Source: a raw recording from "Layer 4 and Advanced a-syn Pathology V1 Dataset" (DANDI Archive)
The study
The authors inject alpha-synuclein preformed fibrils, which seed Lewy-like aggregates, into mouse primary visual cortex (V1) and image neuronal calcium there in living mice: layer 4 at 3-6 months after injection, and another mouse line at a later stage.

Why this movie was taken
It is one of many runs collected to follow V1 activity; nobody chose it for what it shows. It films live Scnn1a-Cre:GCaMP8s mouse 1004, 4 months after injection; the file does not say whether it got fibrils or was a control. The run is labelled DG, read as drifting gratings; stimulus times are not stored. Two-photon imaging shows GCaMP8s, targeted mainly to layer 4 excitatory neurons; it brightens when they fire and does not label aggregates. Left: fluorescence, fixed contrast. Right: same field, dF/F above each pixel's 30th percentile in this clip, black 0% to white +53%; fine speckle is noise, embossed edges are motion. The clip covers raw frames 289-888 of 1500 (10 Hz), 4 averaged per frame: 150 frames, 0-59.6 s, so brief events are blurred. Frames were rigidly aligned and smoothed. Scale not recorded; the view may be rotated or mirrored.

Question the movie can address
Which cells change in brightness during the run, when, and are the changes shared or separate?

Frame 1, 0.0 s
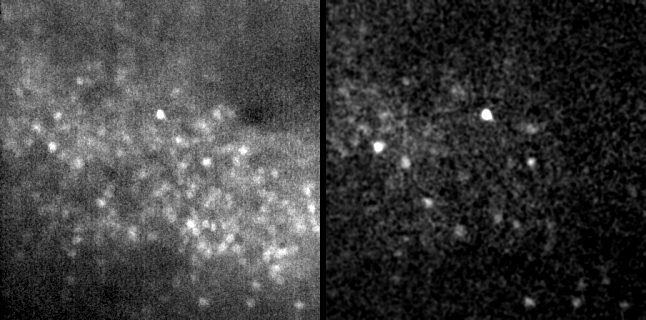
This is a patch of visual cortex in a living mouse, where GCaMP8s is carried mainly by layer 4 excitatory neurons. In mouse V1 generally, these cells receive visual input from the thalamus, excite one another and upper-layer neurons, and are held in check by local inhibitory cells. Spikes open voltage-gated calcium channels, and calcium binding makes GCaMP8s brighten, so each cell body reports its recent firing. Drifting gratings would be expected to recruit cells according to their orientation and direction preferences. Alpha-synuclein aggregates could alter that recruitment, but they are unlabelled here and this mouse's treatment is unknown.

Labelled cell bodies lie in a broad diagonal band within a diffuse glow, probably from dendrites, axons and out-of-focus cells. The darker flanks hold few labelled cells, perhaps because the image plane leaves layer 4 there or vessels shade it.

Activity is sparse as the clip opens. Two well-separated neurons stand far above their own baselines, and a handful of others, including a few at the band's edge, are moderately raised, while most visible cells show little elevation. A cell that is bright in raw fluorescence but dark in dF/F may simply hold more indicator or resting calcium. One frame cannot say whether the active cells share a stimulus or are firing independently.

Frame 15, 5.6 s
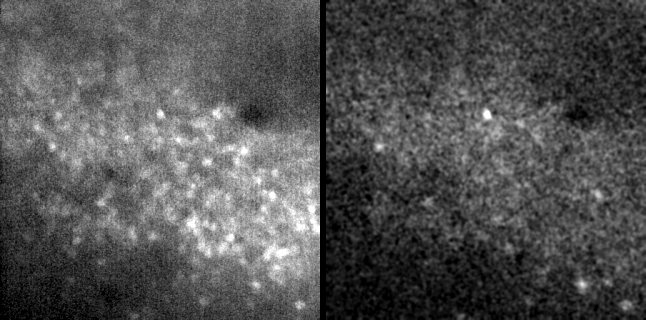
The local network appears to alternate between quiet and widespread low-level activity, with separate cells firing on top. The diffuse GCaMP8s signal across the band rises by 2.8 s, dips, rebounds at 4.0 s, collapses by 4.4 to 4.8 s, then rises more broadly by 5.6 s. Dendrites, axons and out-of-focus cells firing together would produce this, probably driven by a grating or an arousal change. The last rise is about 15-20% over much of the band but weaker in the flanks and in the dark, vessel-like spot, which argues against uniform light leaking in, but slight axial movement could still contribute.

Individual cells do not simply follow this swing. The most active neuron weakens by 4.8 s and recovers at 5.6 s, suggesting renewed firing, while its early strong partner stays dimmer than at the start. One neuron low in the band peaks at 2.8 s and fades; two others, toward the opposite side, stand out at 5.6 s. Different membership in the two episodes would fit different orientation preferences, but without stimulus times that remains a guess.

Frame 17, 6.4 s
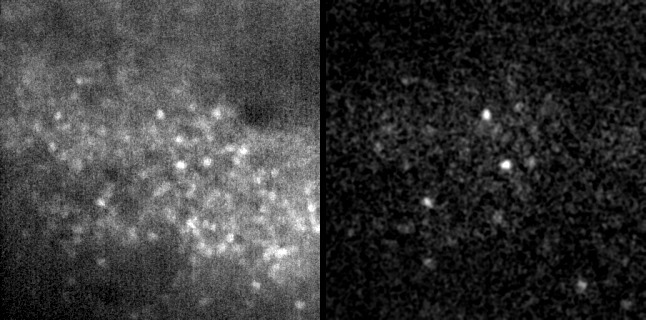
The broad low-level activity ends within about 0.8 s, while a few layer 4 neurons keep firing or start, so single-cell and population signals separate clearly here. The diffuse GCaMP8s glow falls at 6.0 s and is much reduced by 6.4 s, probably because the surrounding dendrites, axons and out-of-focus cells fire less and calcium is pumped out. Axial movement could still contribute to that fall.

One neuron in the middle of the band goes from no clear elevation to strong by 6.0 s and holds to 6.4 s. This abrupt onset suggests a burst of spikes, and because its neighbours do not rise with it, neither glow nor movement explains it well. A second cell, lower in the band, climbs more gradually. The persistently active neuron stays high, while the two cells raised at 5.6 s brighten a little further as the glow first falls and ease only by 6.4 s, so they too outlast the population's start of decline. This staggering could reflect tuning to a changing grating or separate spontaneous firing; the frames cannot distinguish them.

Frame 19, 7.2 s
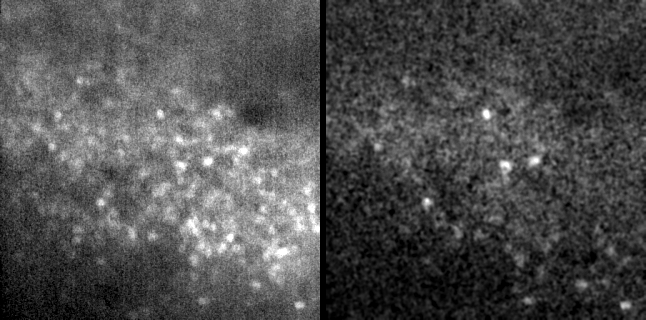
The layer 4 network returns to widespread low-level activity, and the set of strongly active neurons changes again. The diffuse GCaMP8s signal is still low at 6.8 s, then rises across the band and into one flank by 7.2 s, probably reporting renewed firing in many dendrites, axons and out-of-focus cells.

The middle-of-band neuron that burst at 6.0 s stays strong through 6.8 s and then weakens, as a close neighbour that had been only faintly raised jumps to a strong signal. Such a handover could reflect different stimulus preferences or independent firing; it does not show that one cell drives or suppresses the other. A neuron near the far end of the band, one of the two that had eased by 6.4 s, climbs again through 6.8 and 7.2 s alongside the returning glow, so it may share the network's drive. The persistently active neuron remains high.

The weakening cell also changes shape and a dark notch appears beside the persistent one, so slight tissue movement may exaggerate the handover and the broad rise.

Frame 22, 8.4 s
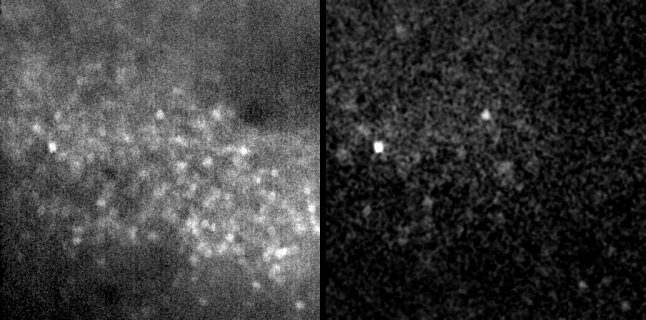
The broad activity episode winds down, and most of the neurons that were strong during it fall quiet while one cell elsewhere bursts. The diffuse GCaMP8s signal drops from 7.6 s and by 8.4 s is less than half its earlier level, with the remnant toward the end where the bursting cell lies. That unevenness could mean one part of the network stays active longer, or that the tissue has tilted slightly.

The neighbouring pair in mid-band dims together, already much weaker at 7.6 s and faint by 8.0 s, as would be expected if both stopped firing and calcium was cleared. The far-end neuron fades too. The persistent neuron weakens but remains clearly active.

The bursting neuron is the early strong partner from the clip's opening, firing again. It is only modestly raised until 8.0 s, then jumps to the brightest signal in the field. Its raw fluorescence rises sharply while its neighbours' does not, so a volley of spikes in that cell is more likely than movement. Its cause remains unknown.

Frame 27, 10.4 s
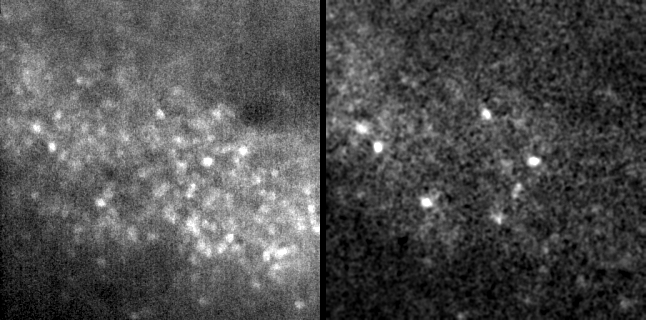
The layer 4 network passes through a quiet trough and then recruits several neurons almost together. The diffuse GCaMP8s signal falls to a low at 9.2 s, edges up at 9.6 s, then rises broadly by 10.0 to 10.4 s. The persistent neuron dips with it, to well under half its opening strength at 9.2-9.6 s, but stays above its surroundings before strengthening again, which fits continued firing at a lower rate.

By 10.0 s that neuron, one low in the band and another across the band are all strong, and a neighbour of the earlier bursting cell climbs through 10.4 s. Such widely spaced cells rising within about 0.4 s suggests shared drive, perhaps a grating or an arousal change, reaching only a subset strongly. The low-band cell had already fired in earlier episodes, so recruitment partly repeats. Slight shape changes hint at movement, but the clear raw brightening of individual cells favours firing.

The bursting neuron stays bright right through the trough. GCaMP8s usually decays in well under two seconds after brief firing, so it probably kept spiking independently of the network lull, although saturation in the dF/F view may hide some decline.

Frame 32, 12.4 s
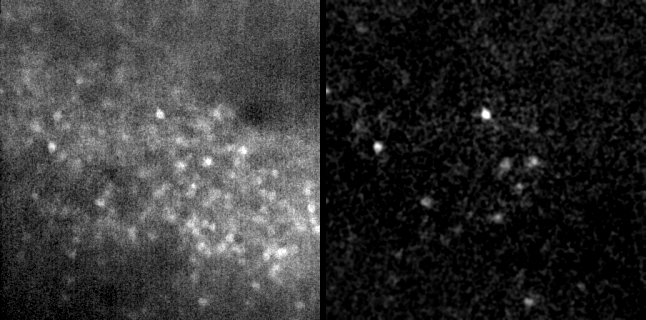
The co-active group breaks apart as the network-wide episode ends, so the neurons that rose together do not switch off together. The diffuse GCaMP8s signal peaks near 11 s, eases from 11.6 s and collapses by 12.4 s, probably as firing falls in many dendrites, axons and out-of-focus cells. That last step also reaches the flanks within 0.4 s, so axial movement or a brightness change may exaggerate it.

The neuron low in the band, the one across it and the bursting cell's neighbour decline over one to two seconds, consistent with waning spiking followed by calcium clearance. The bursting cell and the persistent neuron, the same two that dominated the clip's opening, stay strong, weakening only modestly by 12.4 s, so their firing probably continues through a second lull.

A cell well outside the band rises from 11.6 s, and the mid-band cell that burst at 6.0 s brightens at 12.4 s, both against the falling background. Their onsets therefore look separate from the shared drive, though differing stimulus preferences could also explain them.

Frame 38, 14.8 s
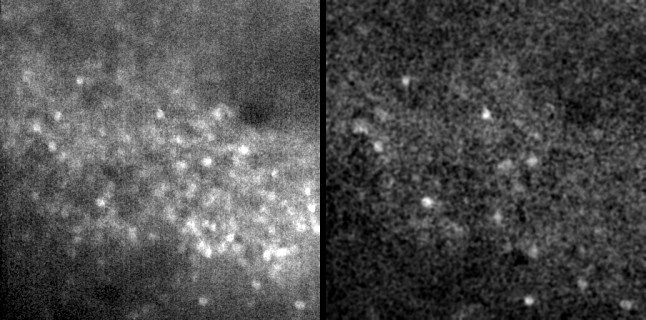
The layer 4 network sinks into its longest lull so far, then re-enters widespread activity in which several earlier neurons take part again. The diffuse GCaMP8s signal sits at its floor from about 12.8 to 14.0 s, then climbs at 14.4 and 14.8 s, reaching one flank as well as the band. The two neurons that stayed strong through the previous decline weaken but remain visible, probably still firing at a lower rate. Some of their loss, and the matching dip of other cells, may come from fading haze overlying them or slight movement.

As the broad signal returns, the low-band neuron of the 10 s episode climbs from faint at 14.0 s to strong by 14.8 s, and another toward the band's upper margin brightens. Its return after roughly four seconds fits a repeating drive. The cell well outside the band also fades and then returns with this rise, which weakens the earlier suggestion that it is separate from shared drive. The persistent neuron does not gain further at 14.8 s, so recruitment is selective, perhaps through stimulus tuning.

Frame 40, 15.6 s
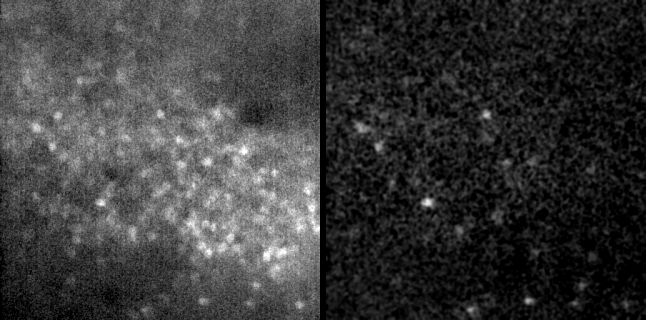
The layer 4 network's latest widespread episode proves brief, and again a small set of neurons outlasts its peak. The diffuse GCaMP8s signal is already falling at 15.2 s and is down to less than half by 15.6 s, probably as many dendrites, axons and out-of-focus cells stop firing. The fall extends into the flanks, so slight axial movement or a brightness change may add to it.

Cells leave at different times. One small neuron away from the crowded part of the band dims sharply by 15.2 s and is nearly lost by 15.6 s, whereas a mid-band neuron holds through 15.2 s and only then drops. The low-band neuron, now the strongest cell, gains further at 15.2 s and barely weakens by 15.6 s, suggesting continued spiking after the shared signal turned down.

Meanwhile a neuron in the sparsely labelled flank goes from faint at 15.2 s to clear at 15.6 s, and appears in raw fluorescence too. Rising against the falling background, it probably began firing separately from the shared episode, or prefers a different stimulus.

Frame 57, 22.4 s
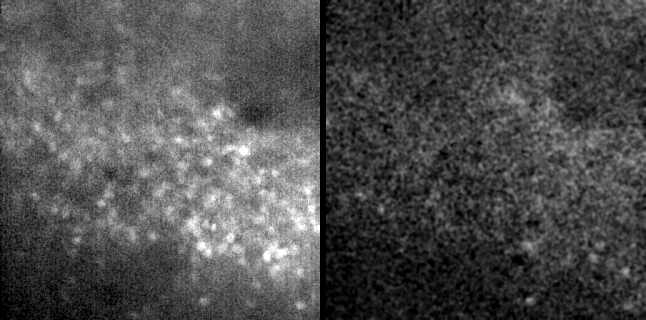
The layer 4 network completes another full cycle, from lull to broad activity to lull, and is entering a third broad phase that engages few neurons strongly. By 16.8 s the cells that outlasted the previous episode have nearly faded, including the strongest, so their prolonged firing probably stopped soon after the population's.

The diffuse GCaMP8s signal is up by 18.0 s and stronger at 19.2 s, when a cell or tight group beside the dark, vessel-like spot stands out. One flank neuron, bright at 15.6 s, disappears in the lull, is bright through this rise and is nearly lost by 20.0 s, so it may share the network's drive. Against that collapse, another flank cell and one at the band's margin appear; the margin cell persists at 21.2 s but not at 22.4 s.

The 22.4 s glow has few bright cell bodies, which fits weak firing across many cells, though its spread into the flanks leaves movement or a brightness change possible. The recurrence could reflect repeated gratings or arousal.

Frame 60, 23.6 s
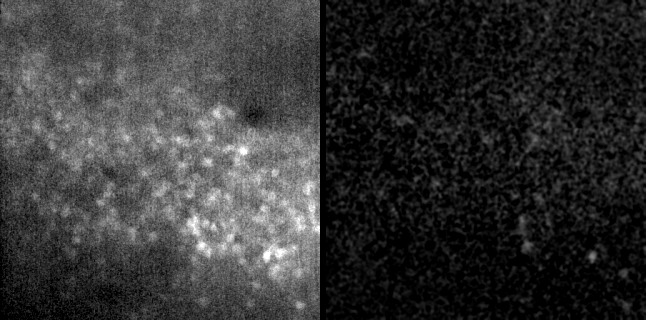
The layer 4 network finishes its third broad phase in this stretch and heads back into a lull, with few neurons strongly recruited. The diffuse GCaMP8s signal peaks at 22.8 s, its strongest so far, eases by 23.2 s and has lost about four fifths of its rise by 23.6 s. This probably reports weak firing across many dendrites, axons and out-of-focus cells stopping together, but the flanks rise and fall too, so axial movement or a brightness change could exaggerate it.

One neuron low in the band goes from faint to clearly strong at the peak, holds to 23.2 s and is still visible, though dimmer, in the remnant. That outsized jump suggests its own burst of spikes on top of the shared swing, followed by calcium clearance. A second low-band cell, already raised at 22.4 s, also outlasts the collapse.

Several other cells stand out briefly at 23.2 s and are mostly lost by 23.6 s; the thinning glow may simply have uncovered them. A margin cell visible at 22.4 s fades while the broad signal peaks, so membership again differs from the population's timing.

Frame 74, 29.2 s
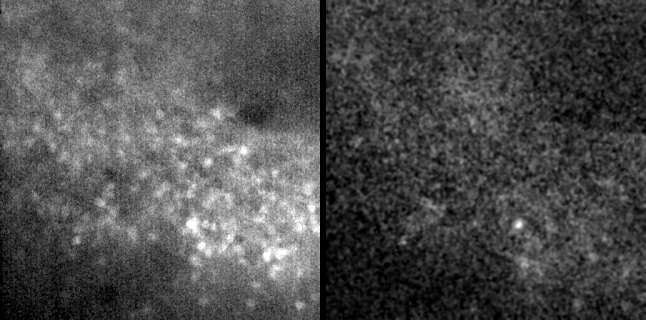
The layer 4 network drops into a deeper lull, passes through a modest intermediate phase, falls silent again and then re-enters broad activity by 29.2 s. The diffuse GCaMP8s signal almost vanishes at 24.4 s, returns modestly at 25.6-27.2 s and bottoms out again at 28.4 s. With the previous peak at 22.8 s, the intermediate phase near 26-27 s keeps the roughly four-second spacing of recent episodes. Whole-field dimming in both lulls leaves axial movement or a brightness change possible, on top of reduced firing.

One low-band neuron that outlasted the earlier episode is lost at 24.4 s, reappears faintly, is strong at 26.4-27.2 s and is nearly gone by 28.4 s. This suggests renewed spiking, not slow calcium clearance. A small signal at the band's opposite end appears in the second lull.

At 29.2 s the broad rise is uneven, with parts of both flanks staying dark. A different neuron becomes by far the strongest within 0.8 s, brightening in raw fluorescence too, so a burst atop shared drive is likely.

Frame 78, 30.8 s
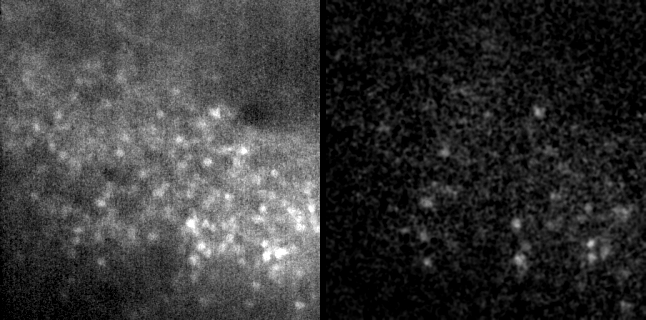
The layer 4 network's shared episode ends again, but this time it leaves an unusually large set of separate neurons active. The diffuse GCaMP8s signal stays raised through 29.6 s, eases by 30.0 s and is down to about a third by 30.8 s, flanks included, so reduced firing fits but axial movement may add to it.

Firing durations differ between cells. The persistent neuron of the first 16 s, silent for many seconds, jumps to strong again at 29.6 s, in raw fluorescence too, and is mostly faded by 30.0 s, as a brief burst would look with this indicator. It is therefore still in view and responsive. The short tail beside it could be a dendrite, or motion. The low-band neuron active in the opening 16 s also returns and holds. The neuron that dominated at 29.2 s holds to 30.0 s, then declines.

Several low-band and margin cells emerge by 30.0 s and persist, while a close group at one end strengthens through 30.8 s, suggesting continued spiking. The cell beside the vessel-like spot stands out only at 30.8 s. Thinning haze may have uncovered some of these.

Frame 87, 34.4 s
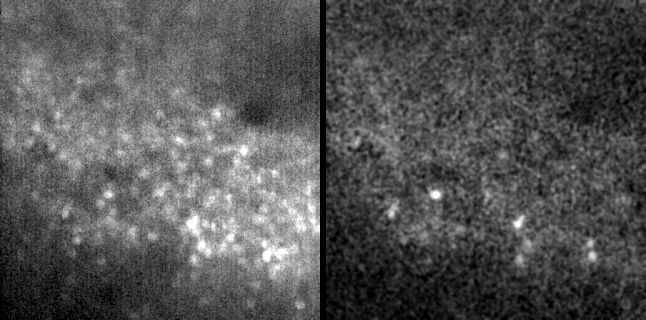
The layer 4 network falls into another deep lull, and two low-band neurons begin firing again before widespread activity returns. Most cells left active at 30.8 s fade by 31.2 s. An uneven GCaMP8s rise at 31.6 s, weaker by 32.0 s, comes with a small jerk of the tissue and a brief flank-cell signal, so it may be partly movement; near silence follows at 32.4-32.8 s. The two low-band neurons, one of them the cell that dominated at 29.2 s, are nearly lost by then, reappear at 33.2 s and are clear at 33.6 s while the diffuse signal is still low. Thinning haze cannot explain that return, so renewed spiking is likely, perhaps from shared input or similar tuning.

By 34.4 s the diffuse signal has risen across the band and flanks, far less in the vessel-like spot. A neuron that switches on at 34.0 s becomes one of the brightest in the field, brightening in raw fluorescence too. It lies just beside the cell active until 32.8 s, so this looks like a different neuron bursting. Another cell nearby and the end group also strengthen. Dark edges and stretched cell shapes suggest movement may add to the broad rise.

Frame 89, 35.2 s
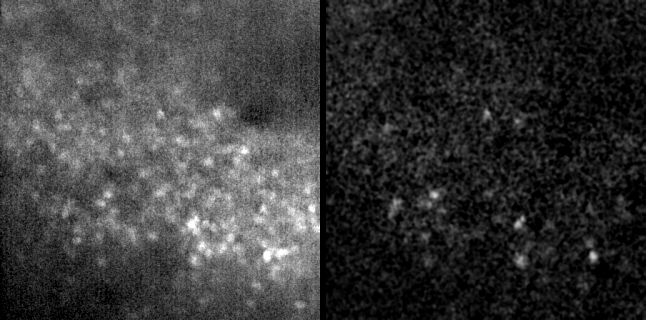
The layer 4 network leaves this widespread episode over about 0.8 s, while several neurons stay active and at least one begins firing. The diffuse GCaMP8s signal weakens unevenly at 34.8 s and is down to about a third by 35.2 s, as expected if many dendrites, axons and out-of-focus cells fire less. The flanks darken too, and a few cells change shape, so movement may contribute.

The neuron that burst at 34.4 s dims but keeps at least half of its rise at 35.2 s. GCaMP8s would clear most of a single burst in that time, so it probably keeps spiking at a lower rate. A faint cell becomes visible beside it at 35.2 s, perhaps uncovered by the thinning haze. The low-band neurons outlast the collapse, and in the close pair toward the band's end one cell nearly fades while the other stays bright, so even close neighbours differ in duration.

The persistent neuron of the first 16 s reappears in the upper band at 34.8 s, in raw fluorescence too, and holds at 35.2 s. Rising as the population signal falls, it probably fires on separate timing or prefers a different stimulus.

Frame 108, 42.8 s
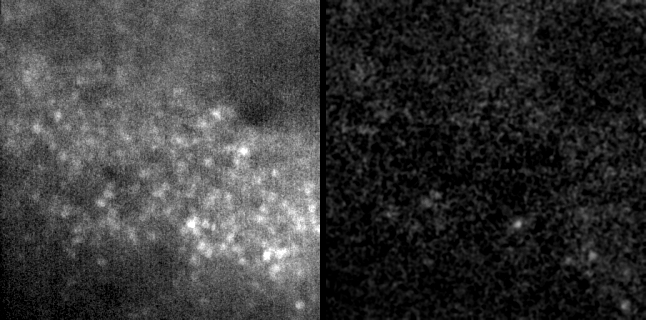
The layer 4 network stays mostly quiet here, with activity concentrated in a few neurons and only one modest band-wide episode. The diffuse GCaMP8s signal is weak at 36.4 s, almost vanishes at 36.8-38.0 s, rises to about half the 34.4 s level at 38.4-38.8 s and falls again by 39.2 s. At 40.4 s it is raised locally around low-band cells, probably from nearby dendrites, axons or out-of-focus cells. By 42.8 s a faint rise favours the flanks and one end over mid-band, so a tilt or movement is as plausible as firing.

One low-band neuron, the same that dominated at 29.2 s, becomes the brightest by 36.4 s and remains visible throughout, dipping near 38.0 s, recovering by 39.2 s and fading slowly after 40.4 s. GCaMP8s clears too quickly for one burst to explain this, so repeated spiking is likely. A close neighbour dips and recovers alongside it, perhaps through shared input, but is nearly lost by 41.6 s. The neuron that burst at 34.4 s also keeps firing, through about 40 s. A flank cell appears with the 38.4-38.8 s rise, in raw fluorescence too, then waxes and wanes to 42.8 s.

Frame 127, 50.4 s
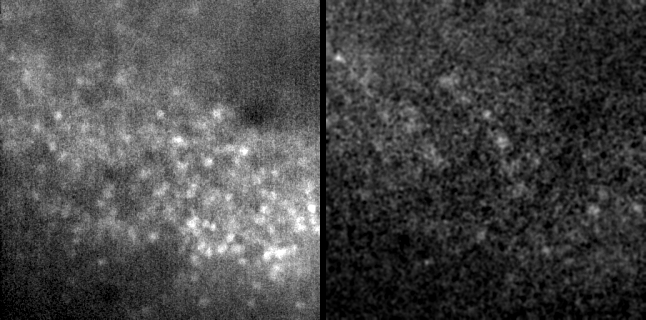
The layer 4 network passes through alternating weak rises and lulls, with two neighbouring low-band neurons firing on staggered timing, before re-entering a broad but modest active phase. The first goes from no clear elevation at 42.8 s to by far the strongest cell at 44.0 s, in raw fluorescence too and against low diffuse GCaMP8s, so a burst of spikes is likely. It is a different neuron from the nearby one active until 42.8 s, which nearly disappears. The second joins by 45.2 s during a band-wide rise, and stays strong at 46.4 s as the first dims and the diffuse signal falls; both are faint by 48.0 s.

At 49.2 s almost everything is silent, perhaps exaggerated by axial movement. By 50.4 s the signal returns, favouring the upper band, where several modestly active cells stand out; two or three also brighten in raw fluorescence. The low-band pair does not rejoin strongly, so recruitment again shifts, perhaps with stimulus preference.

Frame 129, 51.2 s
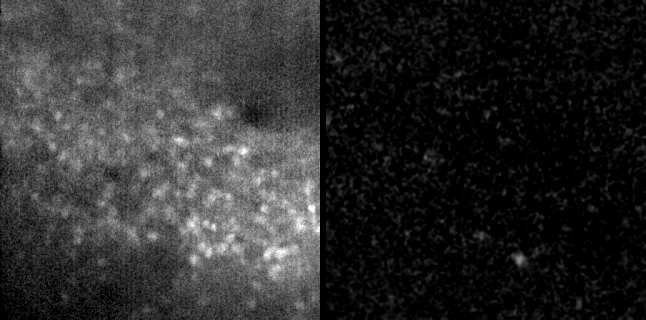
The layer 4 network drops out of its modest broad phase within about 0.8 s, while one low-band neuron starts firing against the trend. The diffuse GCaMP8s signal is already thinner at 50.8 s and near its floor by 51.2 s, as expected if many dendrites, axons and out-of-focus cells fire less and calcium is cleared. The flanks darken as well and some cells look stretched, so movement or a brightness change may deepen the fall.

The upper-band cells do not all leave together. The one at the band's far end weakens first, whereas two neighbouring mid-band neurons still stand out at 50.8 s and are almost lost by 51.2 s, which fits brief firing that ended with, or just after, the population's.

The low-band neuron has no clear elevation at 50.4 s, emerges at 50.8 s and is the strongest cell by 51.2 s, with some raw brightening. Thinning haze alone would not produce that gain, so new spiking is likely, on separate timing or with a different stimulus preference.

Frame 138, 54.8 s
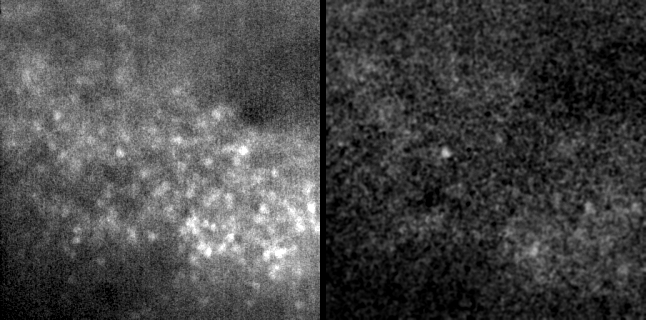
The layer 4 network stays mostly quiet while different single neurons take turns firing, then re-enters a broad active phase at 54.8 s. The low-band neuron that led at 51.2 s has about halved by 52.0 s and is nearly lost by 52.8 s, consistent with waning spiking and calcium clearance. By 52.0 s a neuron at the band's margin, one in the flank and others toward one end stand out against low diffuse GCaMP8s. A field-wide rise at 52.4 s is gone by 52.8 s, reaches the sparse flank almost as strongly as the band and coincides with a slight tissue shift, so movement or a brightness change explains it as readily as firing.

One mid-band neuron, not evident at 52.8 s, switches on at 53.2 s amid near silence, stays clear at 53.6 s, dims by 54.0-54.4 s and strengthens at 54.8 s. It brightens in raw fluorescence too, so spiking that began more than a second before the shared rise is likely. The diffuse signal gathers first around low-band cells at 54.4 s, then spreads, while parts of both flanks stay dark. That favours local firing over a uniform brightness change, though tilt remains possible.

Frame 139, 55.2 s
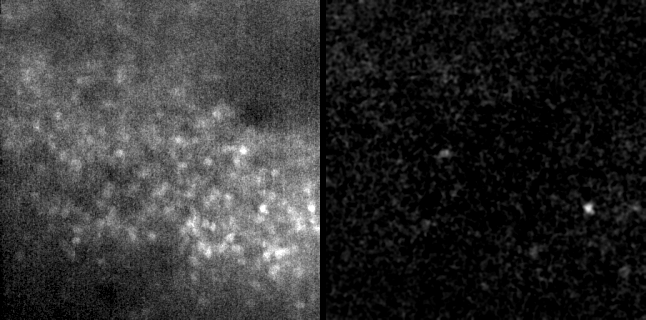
The layer 4 network loses its broad active phase within a single 0.4 s step, while one neuron toward the band's end starts a strong burst. The diffuse GCaMP8s signal falls to near its floor across the band, leaving only a weak remnant toward the upper flank. Reduced firing in many dendrites, axons and out-of-focus cells could produce this, as GCaMP8s clears quickly, but so abrupt a drop that includes the flanks may be deepened by axial movement or a brightness change.

The bursting neuron was only modestly raised during the broad phase and becomes by far the strongest cell, brightening in raw fluorescence too as its neighbours dim. Thinning haze would not do that, so a volley of spikes is likely, perhaps begun with the shared drive and then outlasting it.

The mid-band neuron that fired before the shared rise weakens but stays visible, and the strongest low-band cell nearly fades, so cells again disengage at different rates.

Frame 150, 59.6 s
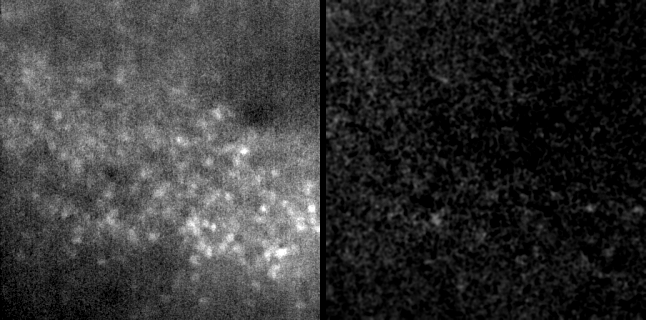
The layer 4 network passes through the clip's deepest lull and a modest shared episode as the clip ends, with the neuron that burst at 55.2 s firing again ahead of it. That cell declines through 56.0 s and is faint at 56.4-56.8 s; the diffuse GCaMP8s signal reaches its lowest value of the clip at 56.4 s. The cell climbs from 57.2 s and is strong again by 57.6 s, while the surrounding signal is still low, so renewed spiking is likely. The band brightens broadly only at 58.0 s, and briefly. The cell stays strong through 58.4 s, after that glow has gone, then declines gradually and is faint at 59.6 s, so its firing probably brackets the shared episode.

The mid-band neuron active at 55.2 s is lost by 56.0 s and does not rejoin. A neuron at the opposite end stands out at 58.8 s, in raw fluorescence too, and is gone by 59.6 s, as a brief burst would be. The final glow favours that end and one flank, where local firing or tilt could explain it.

Across the clip, shared swings coexist with cell-specific firing. Without stimulus times or treatment, neither tuning nor an alpha-synuclein effect can be inferred.

